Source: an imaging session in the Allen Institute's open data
# Running more than doubles picture responses in deep visual cortex, but a few cells go their own way

With no reward to work for, the mouse in this session divided its hour between long runs and long rests. Excitatory cells deep in its primary visual cortex followed suit. Their responses to familiar pictures were about 2.4 times larger during running than at rest, and on average it made no difference whether the mouse was walking slowly or running hard. The responses usually began to grow a few seconds before a run.

Among these picture cells lay a few neurons with other concerns. One burst mainly when the mouse was still. One was suppressed by every picture and filled the gaps between them. Several reported the direction of eye movements, even in front of a blank screen. And for the first five minutes the mouse itself braked when the picture changed, then largely gave this up. The extra cortical response to a change weakened too, but apparently later.

## The circuit and the experiment

Primary visual cortex receives the retinal image through the thalamus. Layer 4 takes most of that input, and layer 5, just beneath it, sends output to other cortical areas and to subcortical centres. The cells described here lay 375 micrometres below the surface, near the passage from layer 4 to upper layer 5. Depth alone cannot assign them to either layer.

The mouse was a 129-day-old female from the Allen Institute's Visual Behavior project, with the calcium indicator GCaMP6f in its excitatory neurons. Its head was fixed, and it was free to run on a wheel. A two-photon microscope followed 128 cells, a few of which may be dendrites, 31 times a second for 75 minutes. Activity is given as percentage change in fluorescence. A "large transient" is a peak above 30%, which probably reflects a burst of spikes.

The mouse had been trained to lick for water when a repeatedly flashed picture changed, and had seen these eight photographs in ten earlier sessions. This was its first passive session: the same kind of sequence, with the water spout withdrawn. Each picture appeared for 250 ms, followed by 500 ms of grey. The hour held 358 changes and 201 omitted flashes. Five minutes of grey screen came before and after, and a 30-second film was then shown ten times.

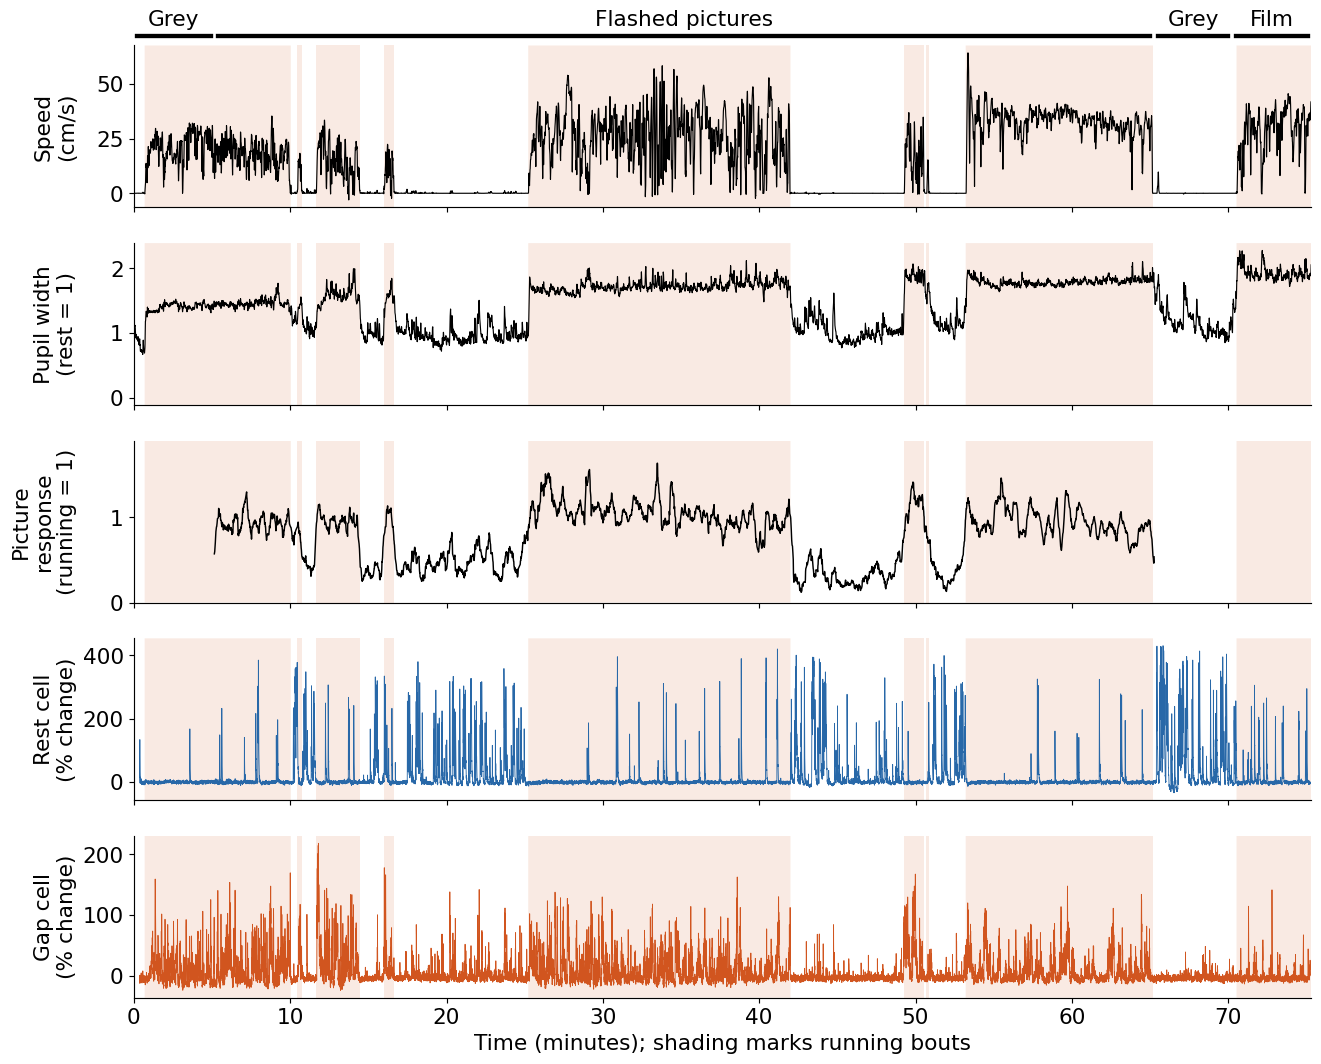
The mouse ran during 60% of the flashes, at a median of 28 cm/s, and rested during 34%. The longest run lasted 17 minutes and the longest rest more than 8. The pupil was 1.7 times wider during running. Because the two states alternated several times, their effects can be told apart from slow drift. The third row of the figure shows the shared response to the pictures rising and falling with each bout. The bottom rows show two cells described later.

## Running raises the gain of picture cells

Forty-seven cells (37%) gave a consistent response of at least 3% to their best picture. No cell reached that size when the flash times were scrambled. Most of these "picture cells" began to respond 65 to 100 ms after a picture appeared, and they were selective: for 29 of them, no second picture evoked even half the best response.

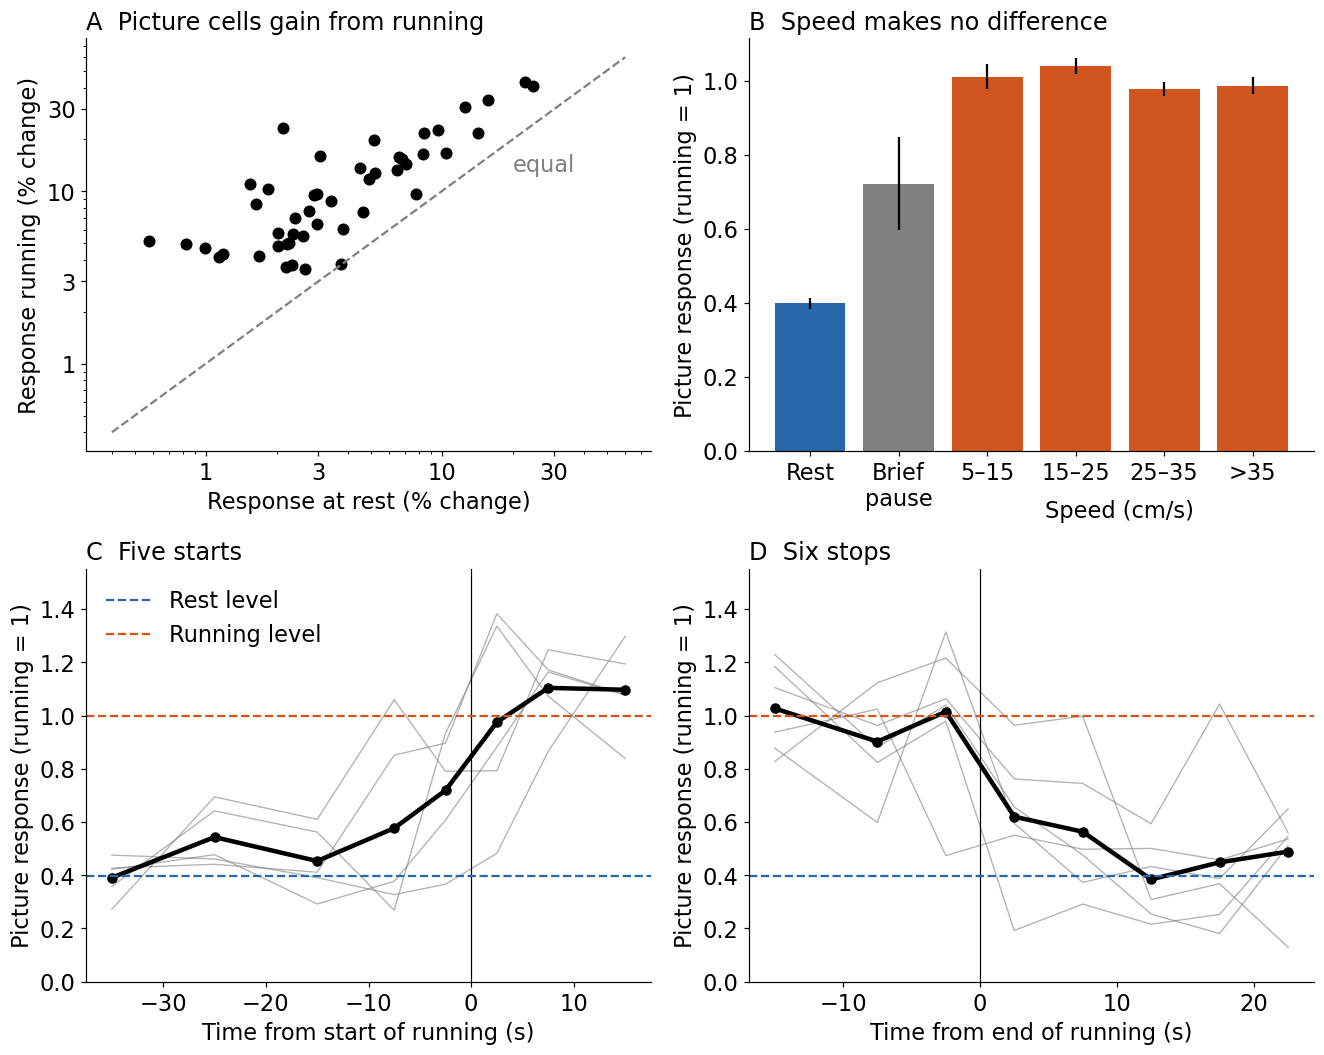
Running enlarged the response of essentially every picture cell (panel A). The median factor was 2.4, and the middle half of the cells lay between 2.0 and 3.3. Preferences changed little, with a median correlation of 0.94 between a cell's eight responses in the two states. The extra gain made the message more dependable. The three strongest cells answered 99–100% of flashes of their best picture during running, and 64–89% at rest. From a single held-out flash, the population identified the picture 99% of the time during running and 75% at rest, where chance is 12.5%. The figures were 95% and 65% just after the picture vanished, when its light could no longer leak into the microscope.

For the population, speed was irrelevant (panel B). Taking the average running response to a repeated picture as 1, the response was 1.01 at 5–15 cm/s and 0.99 above 35 cm/s. At rest it was 0.40. The six running bouts longer than 40 seconds gave values from 0.93 to 1.19, and the five comparable rests gave 0.33 to 0.49. The last long run matched the first, nearly an hour later.

Single cells were less steady. Thirteen grew stronger or weaker with speed, mostly because the eyes pointed differently at different speeds. During running, 30 of the 47 varied with the direction of gaze, half favouring each side, as expected when the picture slides across the small patch of the scene that each cell sees.

The running effect itself held when gaze position was matched, and survived removal of the glow from surrounding tissue. It was the same on flashes with much and with little brain movement. Nor did it come from picking cells that happened to favour running. Of 21 cells chosen for their responses at rest, 19 responded more during running on separate trials, by a median factor of 2.1.

A likely contributor is acetylcholine. In other mice, cholinergic axons in visual cortex signal whether the animal is moving much better than how fast, and stimulating them enlarges visual responses in layer 5 (Yogesh and Keller, 2024, eLife). That fits both the depth and the flat dependence on speed, although in that study acetylcholine explained only part of the running effect. Changes in local inhibition and in thalamic input could also contribute. None of these was measured here.

## The gain rises before the mouse sets off

The mouse began five sustained runs during the pictures (panel C). In the last five seconds before the wheel got going, the picture response already averaged 0.72, against 0.37 for equally long stretches in the middle of a rest. It was raised before four of the five starts, although two starts were preceded by twitches of the wheel and other body movements were not measured. After the mouse stopped, the response lingered at about 0.6 for six seconds and was back at the resting level by about ten (panel D). Five starts are few, and a rise did not guarantee a run: one resting stretch in ten to twenty reached the same level.

So the gain is not simply high or low. In a resting mouse, the response climbed from 0.34 when the pupil was narrowest to about 0.55 when it was widest. Arousal without locomotion thus went with roughly a quarter of the full increase. During short pauses within a run, with the pupil still wide, the response was 0.72. A wider pupil also admits more light, but that is unlikely to be the whole explanation. At roughly matched pupil sizes the response was still 0.99 during running and 0.57 at rest.

Cholinergic and noradrenergic axons in cortex are known to become active before walking begins, and cholinergic activity decays slowly afterwards (Reimer and colleagues, 2016, Nature Communications). The picture cells probably follow a state of this kind, which both precedes running and outlasts it.

## The mouse stops braking, and the change signal weakens later

A picture evoked more activity on its first appearance than on later repeats. Allowing for the calcium that lingers from the preceding flash, the median factor across picture cells was about 1.2 during running and 1.5 at rest. The size is uncertain, since other measures give anything from almost no difference to threefold. The simplest mechanism is adaptation: the inputs used by one picture weaken with repetition, and a new picture arrives through rested ones.

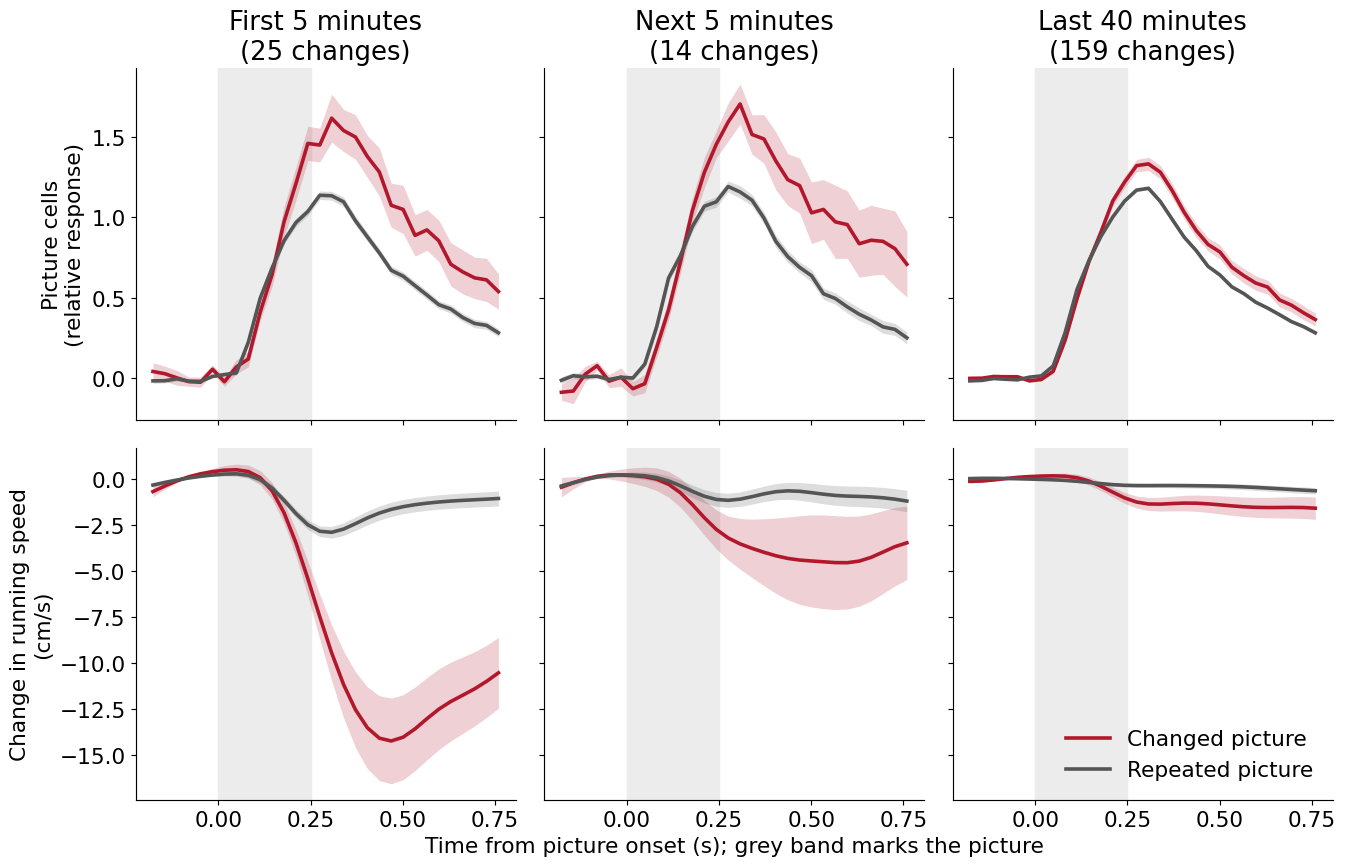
The surprise was in the legs. During the first five minutes, the running mouse slowed by an average of 12.4 cm/s after a change, from a starting speed of about 21. After a repeat it slowed by 2.4 cm/s. It braked by more than 8 cm/s on 17 of 25 changes, compared with 13% of repeats. Braking specific to the change began about 200 ms after the picture appeared, roughly 100 ms after the picture cells began to respond.

In the next five minutes the average slowing was down to 4.1 cm/s. In the last 40 minutes it was 1.4 cm/s, and the mouse braked on only 17 of 159 changes. It ran faster by then, but the braking was also missing at speeds like the early ones.

The cortex followed a slower course (top row, with lingering calcium removed). A change evoked 34% more activity than a repeat in the first five minutes, 32% more in the next five and 12% more in the last 40. The response to repeats stayed level throughout. Within each period, the size of the cortical response did not reliably predict how hard the mouse braked.

One guess is that the early braking was the trained habit of slowing down to drink, which faded when no water came. A fading startle would look similar. The legs seem to have given up before the cortex did, which hints that the behaviour changed in circuits that read this signal or run parallel to it. That order rests on only 14 changes in the middle period, however. Over the whole hour both faded: the braking by almost 90%, and the extra cortical response by roughly two-thirds.

## On a blank screen, a handful of cells take over

The picture cells were nearly silent without something to look at. In almost ten minutes of grey screen, 31 of the 47 produced no large transient at all. Five other cells, 4% of the population, produced 61% of the 520 large transients recorded in that time. They were scattered across the field and only weakly correlated with one another. All five were among the brightest cells, which makes their activity easier to see, and their share ranged from 36% to 74% as the threshold for a transient was raised.

The largest signals came from the "rest cell" in the first figure. It gave no consistent response to a flash, but its transients were enormous, with a median peak of 220%, and they merged into episodes lasting seconds. It produced 10.5 per minute at rest and 1.4 per minute during running. It behaved the same way on the grey screen, where the mouse mostly ran before the pictures and rested after them: 10.6 per minute at rest against 0.2. The pictures were therefore not what drove it.

It does not look like a drowsiness signal. Within rest, the cell was if anything more active when the pupil was wider, averaging 58% with the widest pupils and 24% with the narrowest, although that link was weak and inconsistent between rests. During running, when the pupil was wider still, it averaged under 10%.

Altogether only five to eight cells, depending on the measure, were significantly more active at rest, and none of them was a picture cell. Roughly 40 were more active during running. The rest cell may be a bursting layer 5 pyramidal neuron that is inhibited by interneurons recruited during running. This is a guess, although running is known to raise the activity of several classes of inhibitory cell in visual cortex (Pakan and colleagues, 2016, eLife).

## One cell fills the gaps between pictures

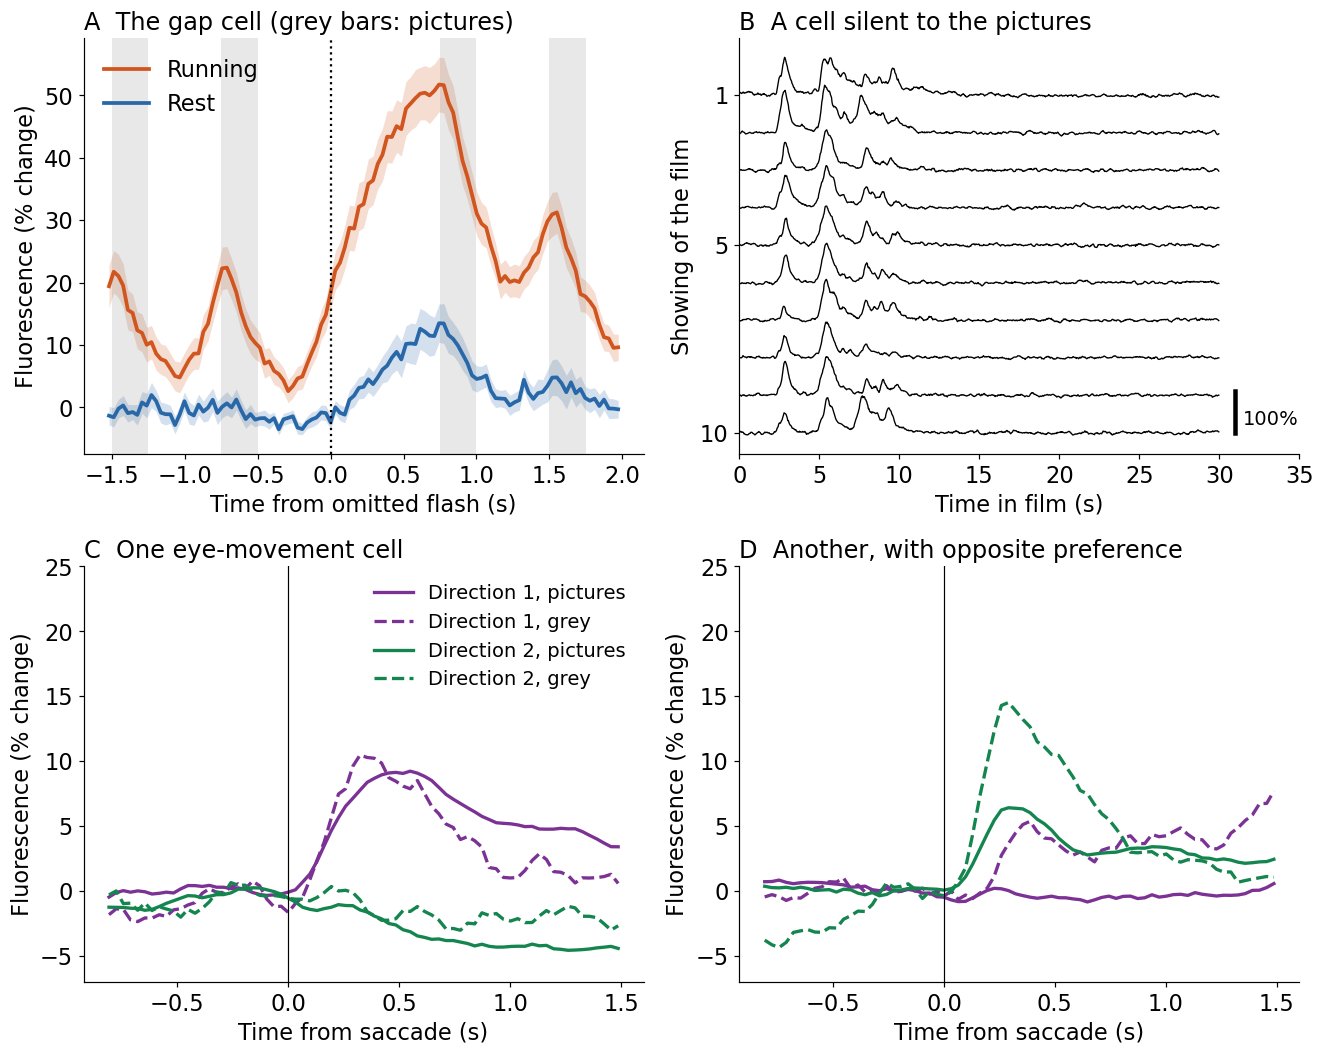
Another of the five, the "gap cell", ran in opposite phase to the picture cells (panel A). Its activity fell after each of the eight pictures. While the mouse ran, its signal dropped to about 5%, began to recover roughly a quarter of a second after the picture vanished, and reached 20% by the next flash. When that flash was omitted, the signal kept climbing to 51%, and collapsed when a picture finally came. At rest the same omission brought it to only 13%.

Such cells were rare. Only three of the 128 rose significantly during omissions, and the other two did so far more weakly. This population carried no widespread alarm about the missing picture.

The gap cell need not be predicting anything. Its rise began before the omitted flash was due and simply continued. It was also active on the prolonged grey screen, where no picture was imminent, with 10 transients per minute during running and 1 at rest. The economical explanation is that running supplies steady excitation, each picture interrupts it with inhibition, and the cell rebounds when the picture goes. The rebound seems substantial. Activity at the end of an omission was about three times the running average on prolonged grey, and between flashes it climbed about three times higher after one particular picture than after most others.

Electrical recordings in this task likewise show cortical firing ramping through omissions without a break (Nitzan and Buzsáki, 2025, Science Advances). With familiar pictures, the pattern is typical of VIP interneurons, a class of inhibitory cell, and rare in excitatory cells of the upper layers (Garrett and colleagues, 2020, eLife). Here it appears in a deep cell of a mouse line that labels excitatory neurons. The cell may share inputs with the VIP cells or be released from inhibition by them.

## A few cells report which way the eye jumped

The mouse made 654 rapid horizontal eye movements, or saccades, during the pictures. Seven cells responded clearly after them, six to one direction and one to the other. That alone could be a visual response to a shifting picture. But four of the seven responded again, after saccades in the same direction, among the 49 made in front of the grey screen. Only one of those four was a picture cell.

The clearest rose by 8% after its preferred saccades during the pictures, 9% on grey and 10% when the mouse was resting. It did not rise after saccades the other way (panel C). Its preferred saccades tended to coincide with slowing of the wheel and a slight shift of the brain, yet neither evoked anything without a saccade. The cell with the opposite preference (panel D) is a weaker case: it did not respond at rest, and its preference on grey was of borderline significance.

Mouse visual cortex is known to receive a non-visual signal of saccade direction from the pulvinar, a higher-order nucleus of the thalamus (Miura and Scanziani, 2022, Nature). That is a plausible source. Electrodes in that study found saccade responses in about two-thirds of neurons, so calcium imaging may be revealing only the strongest. The edges of the screen also move across the retina during a saccade, and a visual contribution cannot be excluded.

## Many quiet cells were waiting for another scene

Eighty-one cells did not qualify as picture cells. The film drove 36 of them to a repeatable peak of at least 10%, and it drove 67 cells in all. The cell in panel B produced no large transient in the whole hour of pictures. It then reached 80–110% at the same moment of the film on all ten showings. The reverse also occurred: two of the three strongest picture cells had no measurable film peak. Across the population, strength of response to the pictures said almost nothing about strength of response to the film (rank correlation 0.10).

Running cannot account for the newly responsive cells, since the mouse also ran through most of the pictures. Narrow selectivity probably can. Eight still photographs sample very few of the shapes, and none of the movements, that a cell might prefer. The film was also less familiar, and this session cannot separate that from its richer content.

Forty-five cells, 35% of the total, met neither standard. Most produced occasional large transients, and showed faint stimulus-locked signals too small to distinguish confidently from those of neighbouring tissue. Since a cell could stay silent for an hour and then respond ten times out of ten, their failure to qualify is weak evidence that they are not visual.

## What this session adds

Stronger visual responses during running are well established. This one field of view in one mouse shows the form the effect can take near the border of layers 4 and 5: a 2.4-fold step, on average indifferent to speed, sustained for many minutes and tending to begin before the run. It also shows that the state change is more than a turning up of the volume. During running the picture cells are amplified, the gap cell comes alive and the rest cell quietens, so different neurons speak for this patch of cortex. How common the rarer kinds of cell are, and where they send their signals, remains open.

